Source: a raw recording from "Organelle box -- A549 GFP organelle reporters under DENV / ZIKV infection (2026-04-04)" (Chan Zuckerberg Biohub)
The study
Live A549 human lung adenocarcinoma cell lines, each with one GFP-tagged organelle marker, were imaged in 3D every 6 h on a spinning-disk confocal, either uninfected or infected with Dengue or Zika virus, to build an archive of organelle imaging under infection.

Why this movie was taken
It is one of 8 Zika fields (well A3) with the LAMP1 marker; nobody chose it for what it shows. Left, grey: GFP-LAMP1, a marker for lysosomes, as a maximum projection that may not span the full cell depth, shown with gamma 0.7; the brightest parts can saturate. Right, grey: label-free phase reconstructed from brightfield, one plane. Five frames, at 0, 6, 12, 18 and 24 h after the first; filming began a few hours after virus was added (exact delay and dose not given). 0.352 µm per pixel. No channel reports which cells are infected. Cells may move, divide or detach unseen between frames. There is no correction for bleaching, drift or focus. Uninfected (A1) and Dengue (A2) fields share the display settings; each condition with this marker is one well, so fields are not independent replicates.

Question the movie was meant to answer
Do the GFP-LAMP1 signal and the appearance of the cells change over 24 h in the Zika-infected well, and if so, how and in which cells?

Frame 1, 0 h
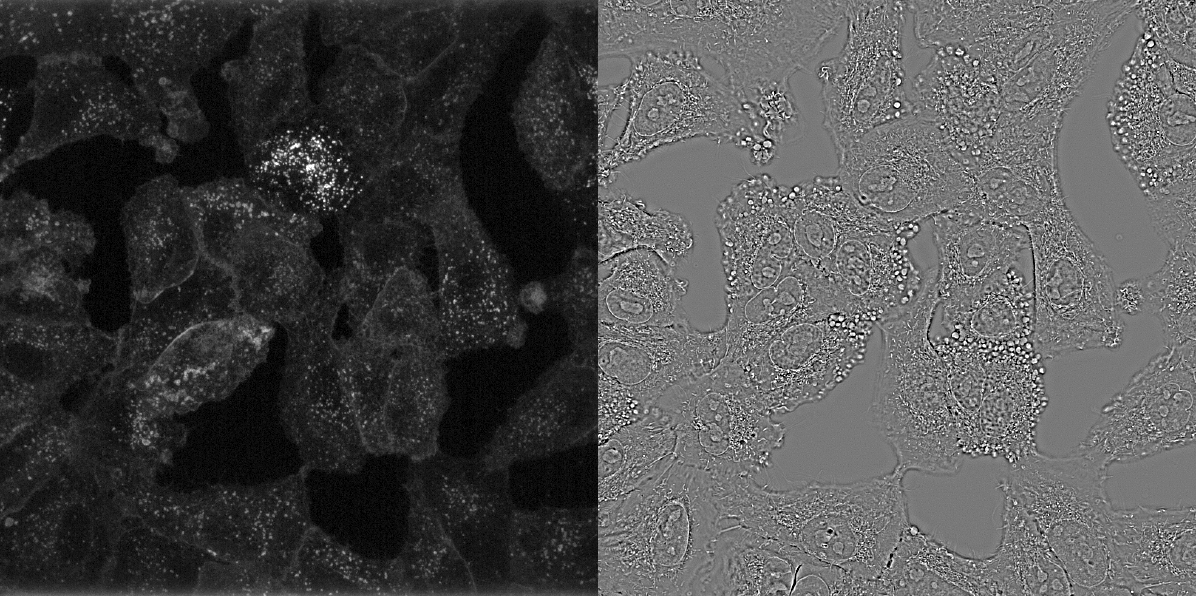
These A549 cells are adherent lung epithelial cells that keep lysosomes, acidic compartments that digest endocytosed and autophagic cargo, spread through the cytoplasm. LAMP1 is a glycoprotein of the lysosomal and late-endosomal membrane; new copies pass through the ER and Golgi, and some reach lysosomes by way of the plasma membrane. In other work, Zika enters by endocytosis, fuses from acidified endosomes and replicates on remodelled ER, so infection could alter lysosome number, position or LAMP1 traffic, and may eventually kill cells.

Now the layer is mostly spread and attached, with gaps between cell groups and intact nuclei with nucleoli. Most cells carry small, separate LAMP1 puncta, denser around the nucleus in some, over a weak diffuse signal and faint cell outlines that probably reflect surface LAMP1. Expression is already uneven: one flat cell is packed with very bright lysosomes, while an elongated neighbour has clumped signal and a bright edge. Since the line varies, neither can be called infected.

Many cells hold round, refractile bodies, crowded at free edges or over the cell; these could be lipid droplets, vacuoles or surface blebs. A few small rounded bodies suggest limited cell damage or shedding. With virus already present for hours, this is an early reference, not an uninfected baseline.

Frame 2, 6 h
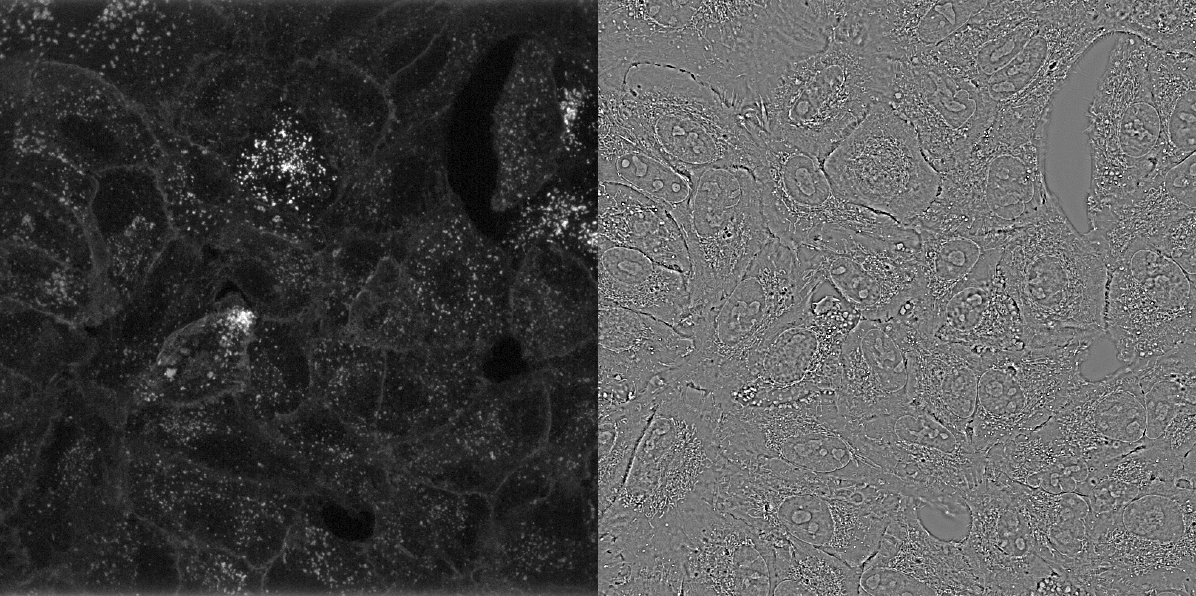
The A549 cells have spread and migrated into the open spaces, making a nearly continuous layer: cell-free area falls from about 13% to 2%. Unseen divisions may have contributed. The round refractile bodies that crowded free edges have largely gone as cells flattened, which favours transient surface blebs over lipid droplets, although a different focal plane could hide some. Uninfected cells of this line carry similar bodies at free edges, so they are not a sign of Zika. The early layer was probably still settling, and there is no widespread cell killing yet.

Most cells keep separate LAMP1 puncta scattered around dark nuclei, with faint borders now outlining cell contacts, so no common lysosomal clustering or loss appears. The very bright cell stays intact with packed lysosomes, but its shape has changed: its edges have drawn in and thickened, and grainy cytoplasm now hides the single nucleus that was plain at 0 h. It may be thickening or preparing to divide, though a focus change could also hide the nucleus. Similarly bright cells at the opposite margin probably moved in, though rising signal is possible. The elongated cell differs: its LAMP1 has gathered mainly into a dense clump at one end, and refractile bodies persist around it, suggesting stress, but infection cannot be assigned.

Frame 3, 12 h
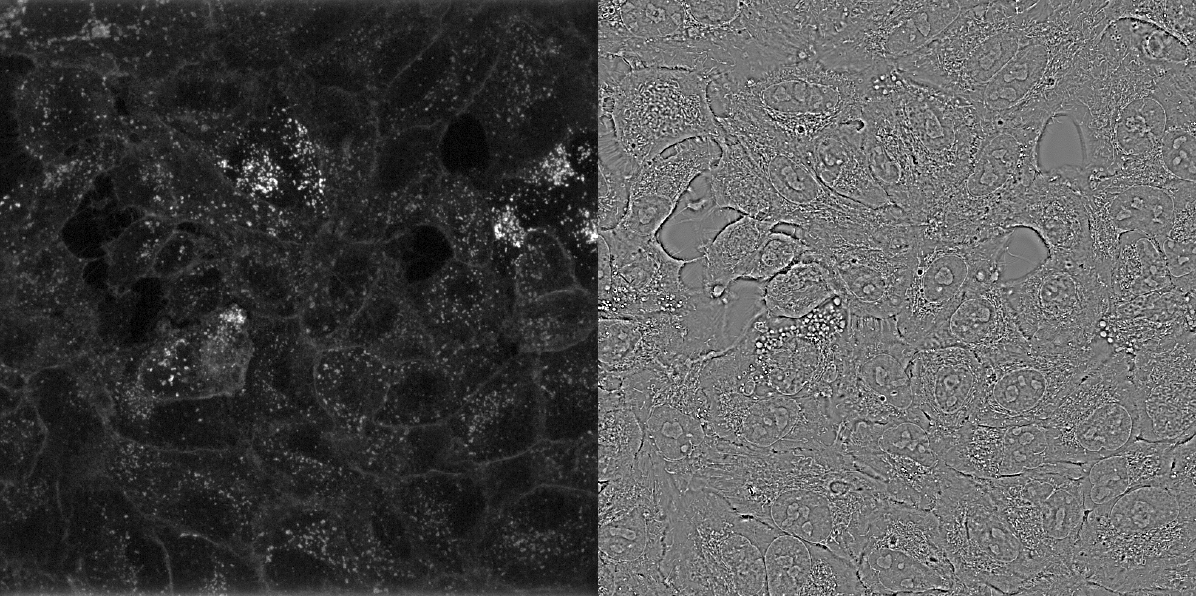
The very bright cell has probably divided. Two smaller nuclei now lie where it had one large nucleus at 0 h, each with its own group of bright lysosomes, so the lysosomes appear to have been shared between two daughters; division itself fell between frames, and a neighbour moving in cannot be fully excluded. Bright cells at the opposite margin hold compact clusters beside large intact nuclei.

The layer is still moving and mostly intact. The long gap at one margin has narrowed to an oval, and the small gaps seen at 6 h have closed, but another has opened between cells nearby. Larger openings have appeared beside the elongated cell, where flat neighbours have given way to two small cells lying together and one domed cell with thick edges and no clear nucleus. They could be rounding up for, or respreading after, division; weakened adhesion or damage could look similar.

The elongated cell keeps its LAMP1 clump, shows more diffuse signal and a bright border, and lies under larger, grape-like refractile bodies, probably vacuoles or blebs. Zika can cause ER-derived vacuolation in other work [PMC6971992], but this cell was abnormal from the start. Most other cells keep scattered puncta, so there is still no shared lysosomal response.

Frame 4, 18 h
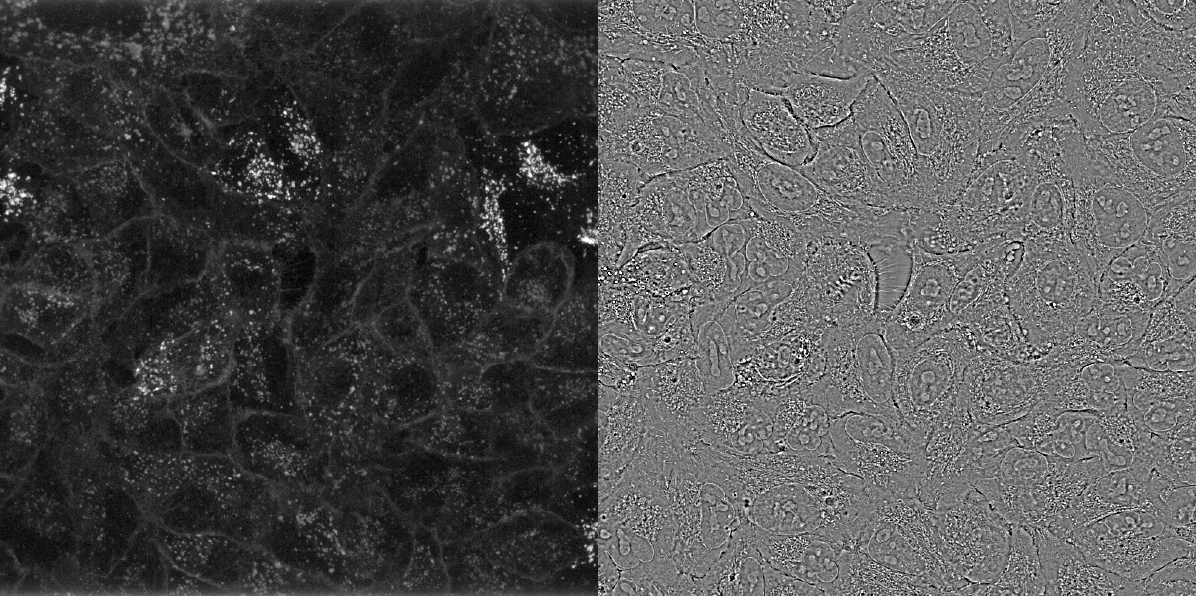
The cells have resealed the patch that was losing its spread, so the retraction at 12 h was temporary, not the start of spreading damage. Several nuclei now lie close together there, some side by side, which fits cells that rounded, divided and respread; neighbours moving in could also have filled it. The two gaps nearer the opposite margin are mostly filled. One small gap now lies between cells nearby, crossed by thin LAMP1-positive strands, probably retraction fibres. In other work such fibres hold rounded mitotic cells and guide daughters as they respread [PMC7614879], but neighbours pulling apart also leave them.

What appears to be the elongated cell has fewer conspicuous refractile bodies, and its dense LAMP1 clump has dispersed into separate puncta. Most of these now lie at the end opposite the former clump, so its lysosomes have been redistributed, while its border remains bright. This argues against steadily progressive Zika-induced vacuolation, though tracking it across 6 h is uncertain.

The two groups of very bright lysosomes still lie beside two separate nuclei, as expected of daughter cells. Near them, two domed cells with thick facing edges and no visible nuclei may be another dividing or respreading pair. Bright cells at the near margin probably migrated in. LAMP1 borders are somewhat clearer, perhaps from tighter packing or focus, but most cells keep scattered puncta and intact nuclei, without widespread killing.

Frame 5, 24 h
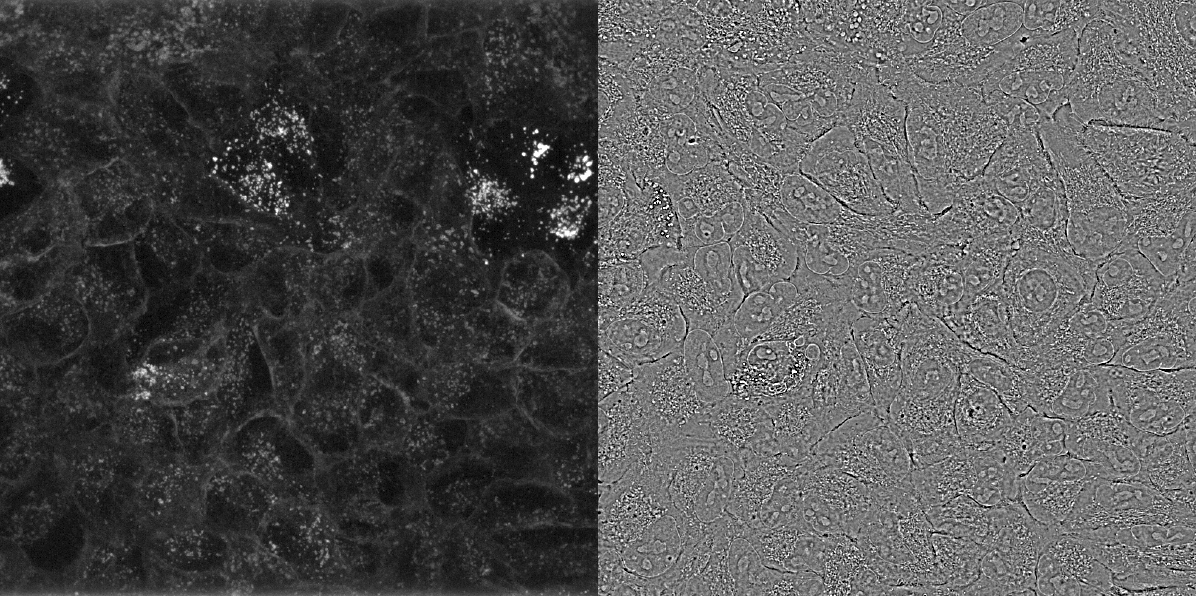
The A549 layer has finished closing rather than breaking down. Neighbouring cells have covered the gap crossed by retraction fibres, and most nuclei look intact, so 24 h of filming brings no widespread killing. Most cells keep scattered LAMP1 puncta and faint borders, without a shared lysosomal shift.

The clearest changes are in the few cells with very bright lysosomes. Near one margin, an elongated trail of lysosomes is gone and a compact group sits beside a large nucleus, probably the same cell drawing its lysosomes together. Next to it, a cell with thick edges, grainy cytoplasm and no visible nucleus holds coarse, very bright LAMP1 bodies in two groups at opposite sides. It may be rounding for division with its lysosomes split in two, but stress with clustered, swollen or fused lysosomes is also possible, and saturation hides their true size. The central bright pair persists: two nuclei, each with its own lysosomes and a clear cell edge between them, supporting an earlier division.

The elongated cell's LAMP1 has condensed again into a dense clump, at the same end where its puncta had collected at 18 h, and refractile bodies surround its nucleus, so its stress persists or fluctuates. A cell near one margin also holds conspicuous refractile bodies. Infection, stress and LAMP1 level remain indistinguishable here.

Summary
A549 cells spread, migrate and adhere to form a sheet, while LAMP1 marks the lysosomes that digest endocytic and autophagic cargo. Zika could act on this system through endosomal entry and ER remodelling, but this movie cannot show either. At 0 h gaps took up about 13% of the field, and many cells carried refractile bodies, probably blebs. By 6 h cells had flattened and filled most of the space. At 12 h a patch around one elongated cell opened as neighbours became small or domed. By 18 h it had resealed with closely set nuclei, which fits division and respreading, leaving a nearby gap crossed by probable retraction fibres, and by 24 h the sheet was continuous and more crowded. Most cells kept scattered LAMP1 puncta throughout, while borders grew somewhat clearer. One cell with very bright lysosomes probably divided between 6 and 12 h, its lysosomes shared between two nuclei thereafter. Coarse bright bodies appeared in another near one margin at 24 h. There was no widespread death.

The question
The movie answers this partly. Cell appearance clearly changes, from gapped and blebbed at 0 h to spread at 6 h and crowded at 24 h. Uninfected fields also have edge blebs and close their gaps, more slowly from a sparser start, so this reads as growth of the layer. Outside the very bright cells, detectable LAMP1 puncta hold steady here (47 to 48 per 1000 µm² of cells) and within about 15% in two other Zika fields, but fall in two uninfected fields (about 37 to 26 and 36 to 19) and one Dengue field (47 to 34). Diffuse LAMP1 signal rises modestly here and falls in those fields. LAMP1 may therefore be kept up in the Zika well, but that well was already brighter and denser at 0 h, each condition is one well, and dimmer lysosomes would also lower the count, so Zika cannot be named as the cause. Distinct changes are confined to the elongated cell (all frames) and a few very bright cells. Infected cells are not marked. Survival does not exclude infection: wild-type A549 layers stayed confluent for six days after low-dose Zika in other work [PMC7349056].

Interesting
1. The elongated cell's LAMP1 shifts from one end (mainly at 6–12 h) to the other (18–24 h). Lysosomes may have been redistributed along microtubules as the cell repolarised. Confidence is moderate for the shift and low for the cause, because its identity across gaps is uncertain. Test: film every few minutes with microtubule and nuclear markers.

2. Coarse, very bright LAMP1 bodies flank a thick-edged cell without a visible nucleus at 24 h. It could be dividing with its lysosomes split in two, or hold fused, swollen or clustered lysosomes. Confidence in either is low, given saturation and one time point. Very bright cells also occur in a Dengue field and at 0 h, and their diffuse signal is not obviously raised, so simple overexpression is unproven. Test: unsaturated 3D imaging with DNA and pH-sensitive dyes and viral-antigen staining, compared with similarly bright uninfected cells.

3. LAMP1 borders sharpen as the sheet closes, though hardly in another Zika field. Crowding may stack taller lateral membranes, or more LAMP1 may reach the surface. Confidence is moderate for the change here and low for the cause. Test: surface LAMP1 staining without permeabilisation at controlled densities, with and without Zika.

